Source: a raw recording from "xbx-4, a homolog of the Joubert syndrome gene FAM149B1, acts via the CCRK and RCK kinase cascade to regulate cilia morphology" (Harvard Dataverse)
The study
The authors study XBX-4, the worm homolog of the Joubert syndrome protein FAM149B1, in sensory cilia. The deposit holds GFP time-lapses of amphid, phasmid and AWA cilia in wild type and dyf-18 mutants (DYF-18 is the worm CCRK kinase), with kymographs and particle velocities.

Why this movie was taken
It is one of many recordings made to follow tagged XBX-4 in cilia and compare genotypes. The deposit includes recordings used for kymographs and others filed as not moving or discarded; which group this one belongs to is not stated, so movement should not be assumed. It shows the head of a live dyf-18 mutant at the amphid cilia. Grey is XBX-4::GFP, from the xbx-4 promoter (inferred from the file name); dendrites and tissue autofluorescence may also appear. Single plane, one channel (488 nm), 365 frames 0.301 s apart, 0 to 109.5 s, 512 x 512 px, 0.133 µm per pixel. No stimulus is recorded; age, immobilisation and orientation are unknown. Lightly smoothed, fixed contrast with gamma 0.64, no bleach correction; brightest spots may clip. Probably motion-aligned by the authors, so shifting black edges and whole-image jumps or rotations may be artefacts.

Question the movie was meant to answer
In a dyf-18 mutant, where is XBX-4::GFP in the amphid cilia, and do any particles move along them, in which direction and how fast?

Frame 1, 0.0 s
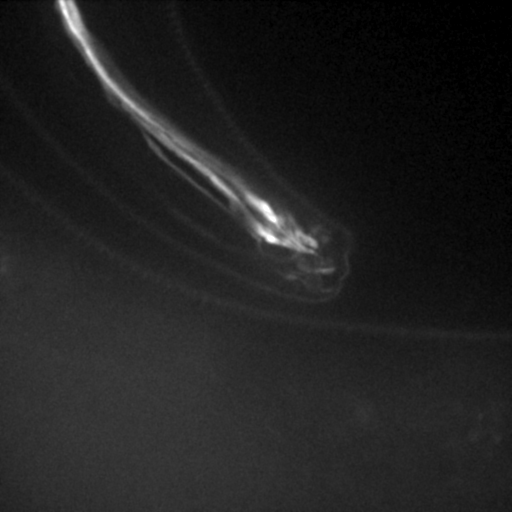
The amphid is a chemosensory organ in the worm's nose. Its neurons send long dendrites forward in a bundle, and most end in cilia that pass through a glial channel to the outside. Cilia are built and maintained by intraflagellar transport (IFT): in wild-type amphids, kinesin-II and OSM-3 carry trains tipward and dynein-2 returns them, at roughly 0.5 to 1.3 µm/s. DYF-18, the CCRK kinase, acts with the kinase DYF-5 to control cilium length, kinesin use and turnaround at the tip. This recording asks whether XBX-4 still enters cilia and moves there without DYF-18.

XBX-4::GFP fills the dendrites, seen as a bright bundle running to the nose with one thin process splitting away and rejoining near the end. It is most concentrated in two swellings that are probably clusters of distal dendrite endings and ciliary bases. Beyond them, dimmer strands reach about 7 µm toward the nose, so XBX-4 probably enters the cilia, although overlap hides individual axonemes and tips. The short, faint rods nearby may be endings of other sensory neurons. The bright bases could reflect a normal pool, impaired entry or simply the greater volume there. One frame cannot show transport, and DYF-18's effect needs a wild-type comparison.

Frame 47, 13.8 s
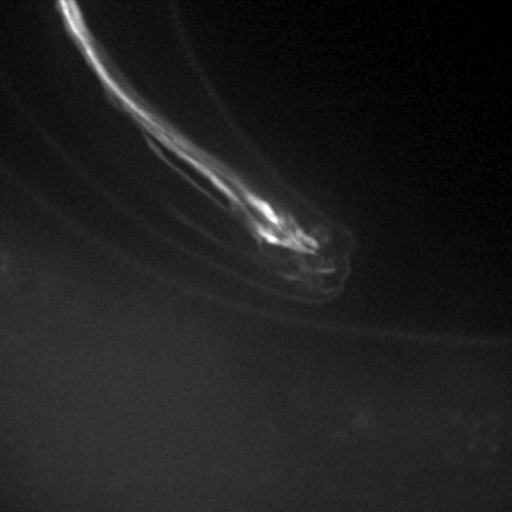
The worm's nose probably draws back and tips, then recovers, while the amphid neurons hold XBX-4 in a steady distribution. With the ciliary bases aligned, the lower lip and its rods swing rearward by about 1 µm by roughly 7 s and are back in place by about 13.5 s. The rod nearest the lip dims during the swing and largely recovers with it, so it left focus rather than losing XBX-4. Weak residual muscle activity could do this, though no muscle is visible.

The same two swellings at the presumed ciliary bases stay brightest, the strands beyond them keep their length, and the dendrites remain filled. No bolus leaves the bases and no new accumulation forms toward the tips. That fits a large standing pool, whether freely diffusing, held in place or replaced as fast as it leaves.

This stability does not exclude IFT. At wild-type speeds a train would cross the roughly 7 µm of strands in about 5 to 14 s, and the crowded axonemes and the moving nose could hide it. Without DYF-18, entry or movement could be altered, but this stretch neither shows nor rules that out.

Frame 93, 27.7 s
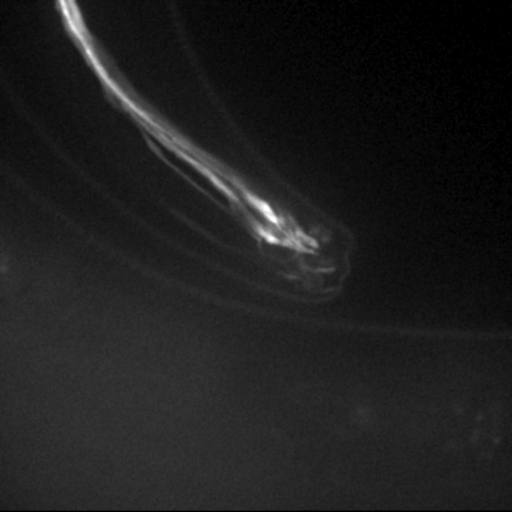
XBX-4 keeps the same distribution through a second 14-second stretch, now with the nose still. The presumed ciliary bases remain its richest sites, the strands beyond them neither lengthen nor gain a lasting bright spot, and the dendrites stay filled. The lower cluster of bases dims slightly, as do the strands and part of the dendrite bundle. With no matching gain in the strands, this is more likely bleaching or a small focus change than XBX-4 leaving for the cilia.

Because the head is quiet from about 15 s, this is one of the best stretches for seeing transport. Followed frame by frame, no track stands out from the background along the strands or dendrites, at any speed from about 0.4 to 1.5 µm/s. Repeated tipward trains adding about 3% or more to the local signal should have shown in the strands. Frequent, bright trains are therefore unlikely here, while weak or rare ones, or ones hidden among overlapping axonemes, remain possible.

The steady pattern says little about how DYF-18 loss affects transport. If turnaround at the tips were impaired, cargo would probably have built up long before recording began, and balanced entry and exit would also look static.

The short rods near the nose persist in place, which fits fixed sensory endings rather than moving particles.

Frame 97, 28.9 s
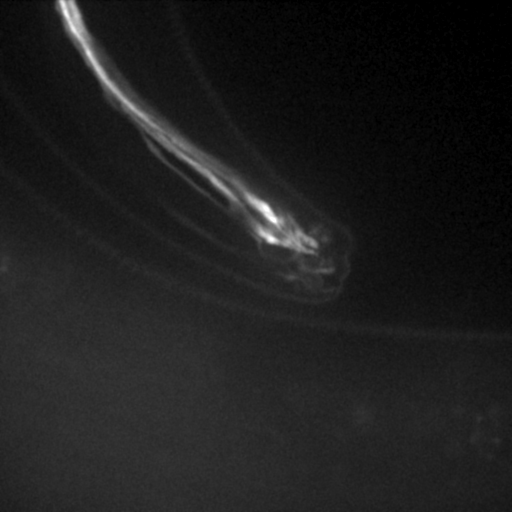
The amphid neurons keep XBX-4 where it was through these 1.2 seconds: richest at the two presumed clusters of ciliary bases, dimmer in the strands beyond and continuous along the dendrites. A train at wild-type speed would cover only about 0.6 to 1.6 µm in this time, stepping 0.15 to 0.4 µm per frame. No distinct spot advances toward the tips or returns to the bases.

This adds slightly to the case against large, bright XBX-4 trains at this moment, but not against transport itself. A few tagged molecules per train could be lost against the standing pool and overlapping axonemes, and 1.2 s could fall between trains. The dendrites also show no travelling puncta, so most XBX-4 there is probably soluble or evenly spread rather than packed into bright carriers. Whether losing DYF-18 contributes to this stillness cannot be judged without wild type.

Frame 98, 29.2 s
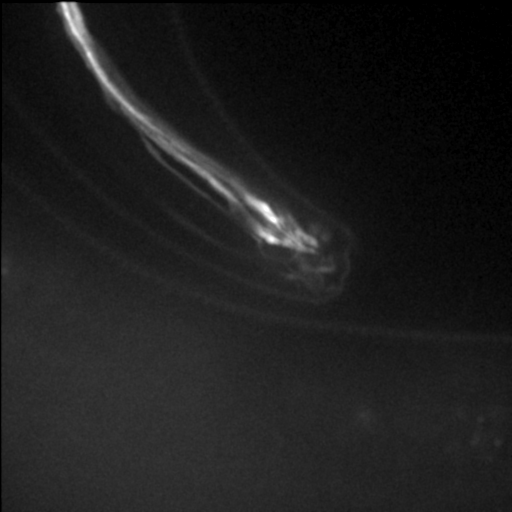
The worm's nose probably starts to draw back during this single 0.3 s step, while XBX-4 stays in place. With the ciliary bases aligned, the rear dendrites, the faint surroundings and the image border all shift together by about 0.3 µm. The nose end has therefore moved rearward relative to both the rest of the head and its surroundings, as a small muscle contraction could produce, though no muscle is visible. The short rods near the nose and the ciliary tips soften slightly, probably from that movement or a small focus change rather than loss of XBX-4.

The two presumed clusters of ciliary bases stay richest, the strands beyond them keep their length, and the dendrites remain filled.

This matters for reading transport, because a wild-type-speed IFT train would step only 0.1 to 0.4 µm per frame, about as far as this shift. Only a spot moving relative to its own cilium would count, and none is resolvable here. DYF-18's effect on transport therefore remains open.

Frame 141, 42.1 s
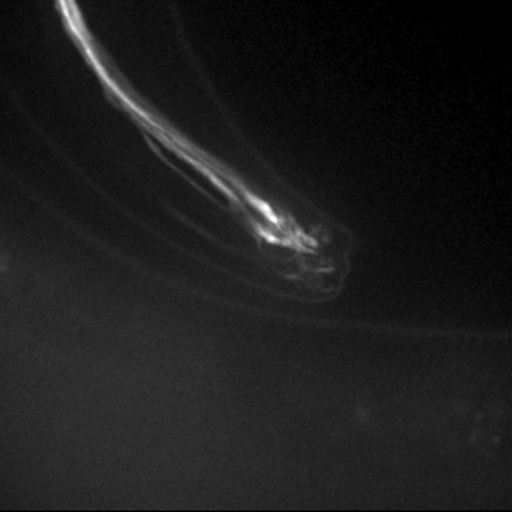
The worm probably draws its nose back by about 1.1 µm, holds it for a few seconds and lets it forward again, while XBX-4 stays where it was. With the ciliary bases aligned, the rear dendrites and the material outside the head shift together until about 30.5 s, stay displaced to about 33.5 s and return by about 36.5 s. Meanwhile the lower lip swings roughly 0.8 µm toward the amphid bundle and its rod tilts, then both swing back. A brief contraction of head muscle followed by elastic recoil could do this, though no muscle is visible.

The dendrites bow sideways by several tenths of a micrometre while the nose is back and straighten as it returns, so they bend under shortening without visible damage. The short rods near the nose, which had softened at 29.2 s, are sharp again in the same positions, which argues against XBX-4 having left those endings.

XBX-4 remains richest at the two presumed clusters of ciliary bases, weaker in the strands beyond, and continuous through the dendrites. The strands gain no length and no lasting bright spot at their ends, so any entry and exit are roughly balanced or too small to see. After the nose settles at about 37 s, no track stands out along the strands frame by frame.

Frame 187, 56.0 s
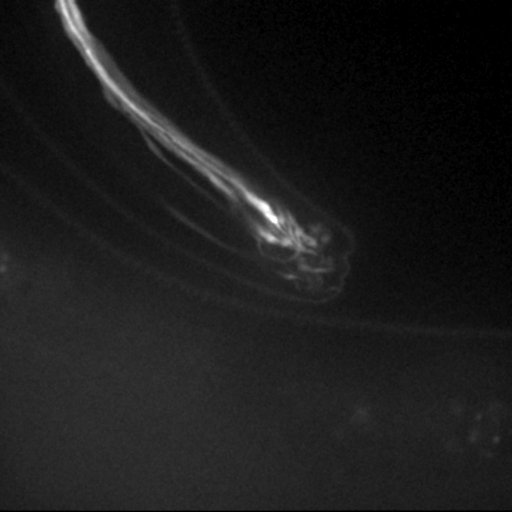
The amphid neurons keep XBX-4 richest at the presumed ciliary bases, until the head probably tilts or drifts through focus between about 54 and 56 s. Before that, the lower cluster only fades slowly; across the shift it loses roughly another 15% and the split-off dendrite process dims. At the same time the separate fine process beside the bundle and several ciliary strands sharpen. Opposite changes in neighbouring structures fit a new optical section better than bleaching alone or XBX-4 moving between them.

This section shows more clearly a thin arc, about 5 µm across, curving from beside the lower cluster back toward the strands. It was already faintly visible earlier in the recording and brightens in place, so it is probably an existing structure rather than new growth. It may be a curved cilium or the edge of a wing-shaped ending, as in AWC, but its cell cannot be identified here.

In the quieter stretch before the shift, no track stands out toward tips or bases frame by frame, and repeated tipward trains adding several per cent to the strand signal should have. Weaker transport without DYF-18 remains possible.

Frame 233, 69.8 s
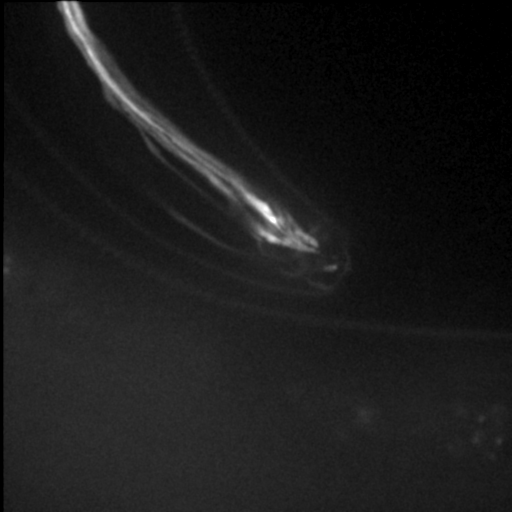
The worm's nose probably moves through focus twice here, bringing different sensory endings into view. The first shift finishes at about 57 to 58 s, when the thin arc and one lip rod are clearest, and partly reverses by about 60 s. A second, larger shift follows between about 66 and 67.4 s: most short rods and the thin arc fade and the lip outline changes shape. The outer ends of the amphid strands brighten by about a tenth while their middle parts dim, so they appear as a compact bundle tapering toward the nose. The dendrites behind them barely change.

The new section shows strands from both presumed base clusters converging, as expected of cilia gathering in the amphid channel. Their visible ends stay about 6 to 7 µm beyond the upper cluster, so the cilia have not grown. A rush of XBX-4 toward the tips could brighten the ends, but would not explain the rods and arc fading together.

One short, bright ending remains near the lip, probably part of a rod seen earlier or a neighbouring ending rather than a particle that travelled there; it holds its place to 69.8 s. With the section changing this much, transport without DYF-18 cannot be judged from these seconds.

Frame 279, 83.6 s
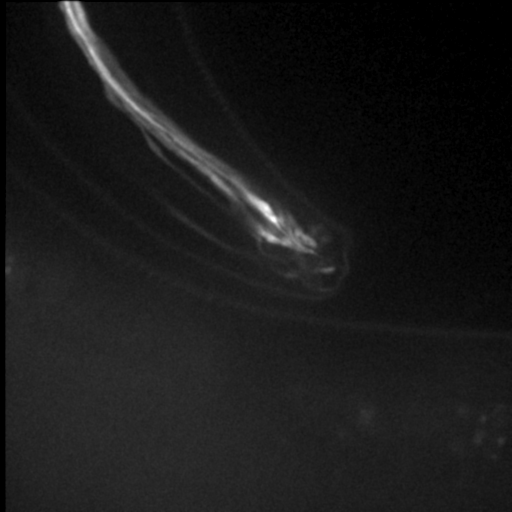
The worm's nose probably moves back through focus, tips rearward and then leaves that section again, while XBX-4 itself stays where it was. Between 72.2 and 74.3 s the short rods and the thin arc beside the lower base cluster reappear together in their earlier places, and the amphid strands lose their compact, tapering look. From about 75 to 79 s the lower lip and its rods then swing rearward by about 0.9 µm relative to the bases, and they return by about 82 s. By 83.6 s the strands taper again, the arc and most rods have faded, and one bright ending stands out near the lip. The dendrites barely change throughout.

This reversal strengthens the earlier reading: the brighter strand ends near 67 s were not a wave of XBX-4 entering cilia, and the arc is a lasting structure. Weak residual muscle activity in the nose could drive such tilting; a lip that moves relative to the nearby bases is hard to explain by stage or focus drift alone.

The two base clusters remain richest and the strands gain no length. Any kymograph spanning these shifts could mistake a cilium crossing focus for moving cargo, so transport without DYF-18 remains unresolved.

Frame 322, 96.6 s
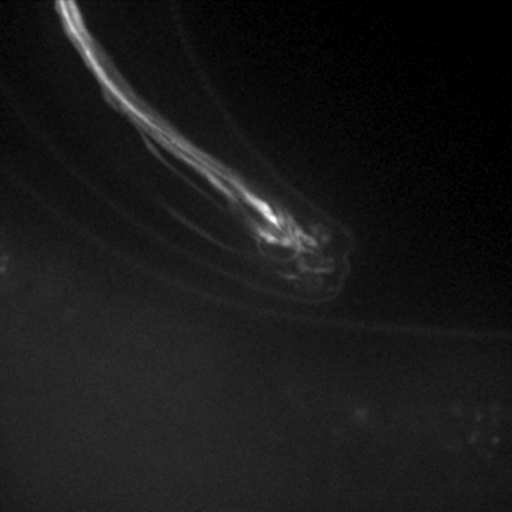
The worm's nose tip probably moves again, changing which sensory endings lie in focus while XBX-4 keeps its distribution. The amphid strands stay tapered until about 87.8 s. They then loosen through 90.2 s, and by 92.4 s the arc and rods are back in their earlier places, where they stay to 96.6 s. The single bright ending near the lip now continues into a longer rod, supporting the idea that it was part of a fixed ending rather than a travelling particle.

With the ciliary bases held in register by the alignment, the rear dendrites and the faint spots outside the head shift together by roughly 0.7 to 0.8 µm. The nose end has therefore moved relative to both, which favours a small head deformation over pure stage or focus drift, perhaps from residual muscle activity.

The presumed ciliary bases remain richest, and no lasting build-up appears toward the tips. The moving nose makes this a poor stretch for testing IFT without DYF-18.

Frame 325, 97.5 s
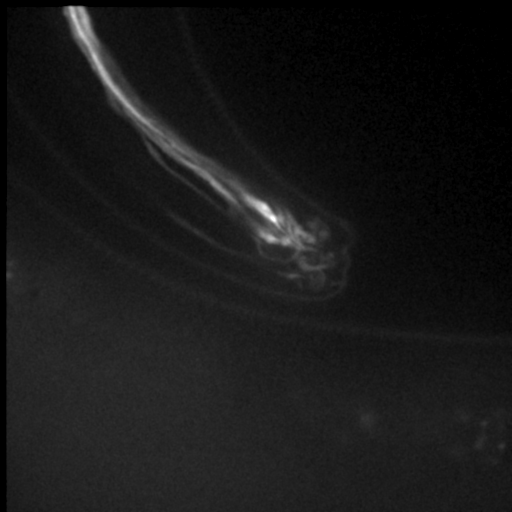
The worm probably draws its nose back, by about 1.1 µm in 0.9 s, with most of the movement in the first 0.6 s. After alignment the base clusters stay nearly in place, while the rear dendrites and the faint material outside the head shift together with the image border. The nose therefore moved rearward relative to both, as in the retraction at about 29 to 30 s and at a similar rate. A brief contraction of head muscle could do this, though no muscle is visible.

The dendrites seem to take up part of the shortening by bending. The bundle and the split-off process bow sideways together by about half a micrometre, with little change in the gap between them, and a rod near the lip becomes more curved.

XBX-4 stays richest at the presumed ciliary bases, and no spot separates from its cilium. Because the retraction is about as fast as wild-type IFT, imperfect alignment could mimic base-directed cargo, so transport without DYF-18 remains unresolved here.

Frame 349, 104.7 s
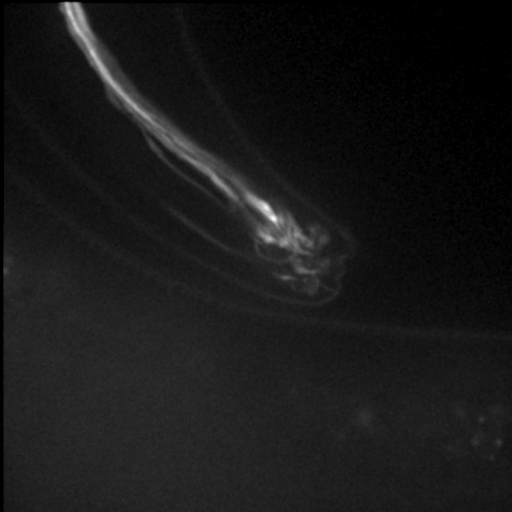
The worm probably continues drawing its nose back and then lets it forward again. Relative to the aligned ciliary bases, the material outside the head and the image border shift about 1 µm further the same way, so the retraction reaches about 2.2 µm in all by roughly 99.5 s. It holds to about 101 s, then reverses by about 1.6 µm by 104.7 s. The return is slower than the initial retraction, as expected if a muscle contraction relaxes and the elastic cuticle recoils, though no muscle is visible.

The endings around the mouth are deformed with the tissue: the rod near the lip folds into a short crescent, its neighbours change shape, and both largely unfold as the nose returns. The dendrite bundle bows by up to about 1 µm and is wavier early on, then smoother at the end, supporting the idea that dendrites bend to absorb part of the shortening.

The recovery is incomplete by 104.7 s: the lower lip and its nearby rods still lie about half a micrometre from where they were before the retraction. The upper base cluster dims and then brightens, while the arc sharpens and then softens. Focus change explains these better than XBX-4 entering or leaving.

No spot can be followed along a cilium, so transport without DYF-18 remains unresolved.

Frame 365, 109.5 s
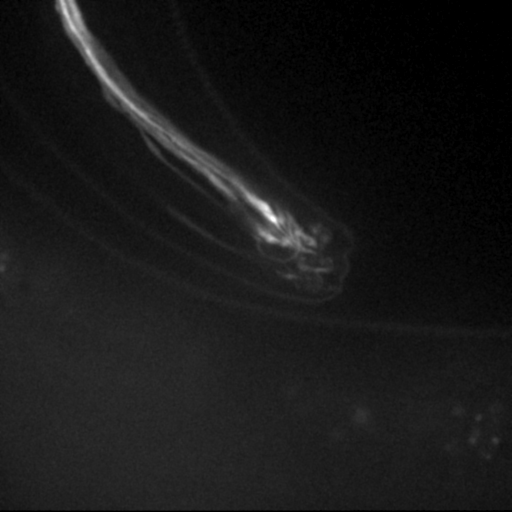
The worm's nose probably finishes relaxing from its retraction. With the ciliary bases aligned, the rear dendrites and the material outside the head shift together by about another 0.5 µm in the recoil direction. The lower lip swings forward by about 0.6 µm, mostly within the first second, then creeps back to its place from before the retraction. The dendrite bundle straightens between its bends, as expected when slack is taken up.

XBX-4 stays richest at the presumed ciliary bases and continuous along the dendrites. The arc beside the lower cluster persists in place.

Over the whole recording, XBX-4 occupies dendrites, bases and probably cilia without DYF-18, with no lasting redistribution. In the stretches when the nose was still, roughly 15 to 28 s and 37 to 54 s, no track stood out from background frame by frame, so they give no direction or speed. Weak or infrequent transport remains possible, and a matched wild-type comparison is needed to judge DYF-18's effect.

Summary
Amphid neurons extend dendrites to the nose and end in sensory cilia, which IFT builds and maintains. In this dyf-18 mutant, XBX-4::GFP fills the dendrites continuously from 0 to 109.5 s. It is richest in two swellings, probably clustered dendrite endings and ciliary bases, and dimmer in strands reaching about 7 µm beyond them, probably cilia. No lasting redistribution appears, so any entry and exit are balanced, slow or too small to see.

The main changes are probably mechanical or focal. The nose swings and recovers within the first 14 s. It then retracts twice: by about 1.1 µm from 28.9 s, recovering by 36.5 s, and by about 2.2 µm from 96.6 to about 99.5 s, recovering by about 106 s. The dendrites bow and straighten both times. Between about 54 and 92 s, the lower base cluster, strands, arc and rods change together and partly reverse as the nose moves through focus. The final view closely matches 56.0 and 96.6 s. Overall dimming probably includes bleaching.

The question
This movie answers partly. Location is fairly clear: without DYF-18, XBX-4 occupies dendrites, presumed ciliary bases most strongly, and probably cilia, as the 0.0, 56.0 and 109.5 s frames show. Overlapping strands and the lack of base or axoneme markers prevent firmer assignment.

Movement is not detected. When the nose was still, about 15 to 28 s and 37 to 54 s, no track along the strands stood out from background at 0.4 to 1.5 µm/s, in either direction. Repeated tipward trains adding roughly 3 to 6% to the local signal should have shown; sensitivity to base-directed or rare trains is less certain. I therefore cannot give a direction or speed, or claim that transport is absent. Two wild-type recordings of the set show only faint slanted streaks and no clearly stronger signal by the same measure, so this result cannot be blamed on losing DYF-18. An isolated, immobile cilium and matched wild-type views are needed.

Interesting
1. A thin arc, about 5 µm across, beside the lower base cluster is faint from the start and clear at 56.0 and 109.5 s. It could be a curved cilium or the edge of a wing-shaped ending such as AWC's. I am confident that it persists but unsure which cell it belongs to. An AWC-specific membrane marker, z-stacks and wild-type comparison would test this.

2. Short rods near the lip and a separate fine process beside the bundle suggest that other sensory neurons, perhaps labial or cephalic, also contain XBX-4. Confidence is moderate, since autofluorescence could contribute. Cell-specific markers and an untagged control would identify them.

3. Dendrites bow by up to about 1 µm as the nose retracts and straighten as it relaxes, in both retractions (about 29 to 36 s and 96.6 to 106 s), which could protect their anchored endings from strain. Bending adds under 1% to their path, so it probably takes up only part of the shortening. Confidence is good for bending and low for protection. Unaligned volumetric imaging with muscle and dendrite markers, during induced contraction, would test it.

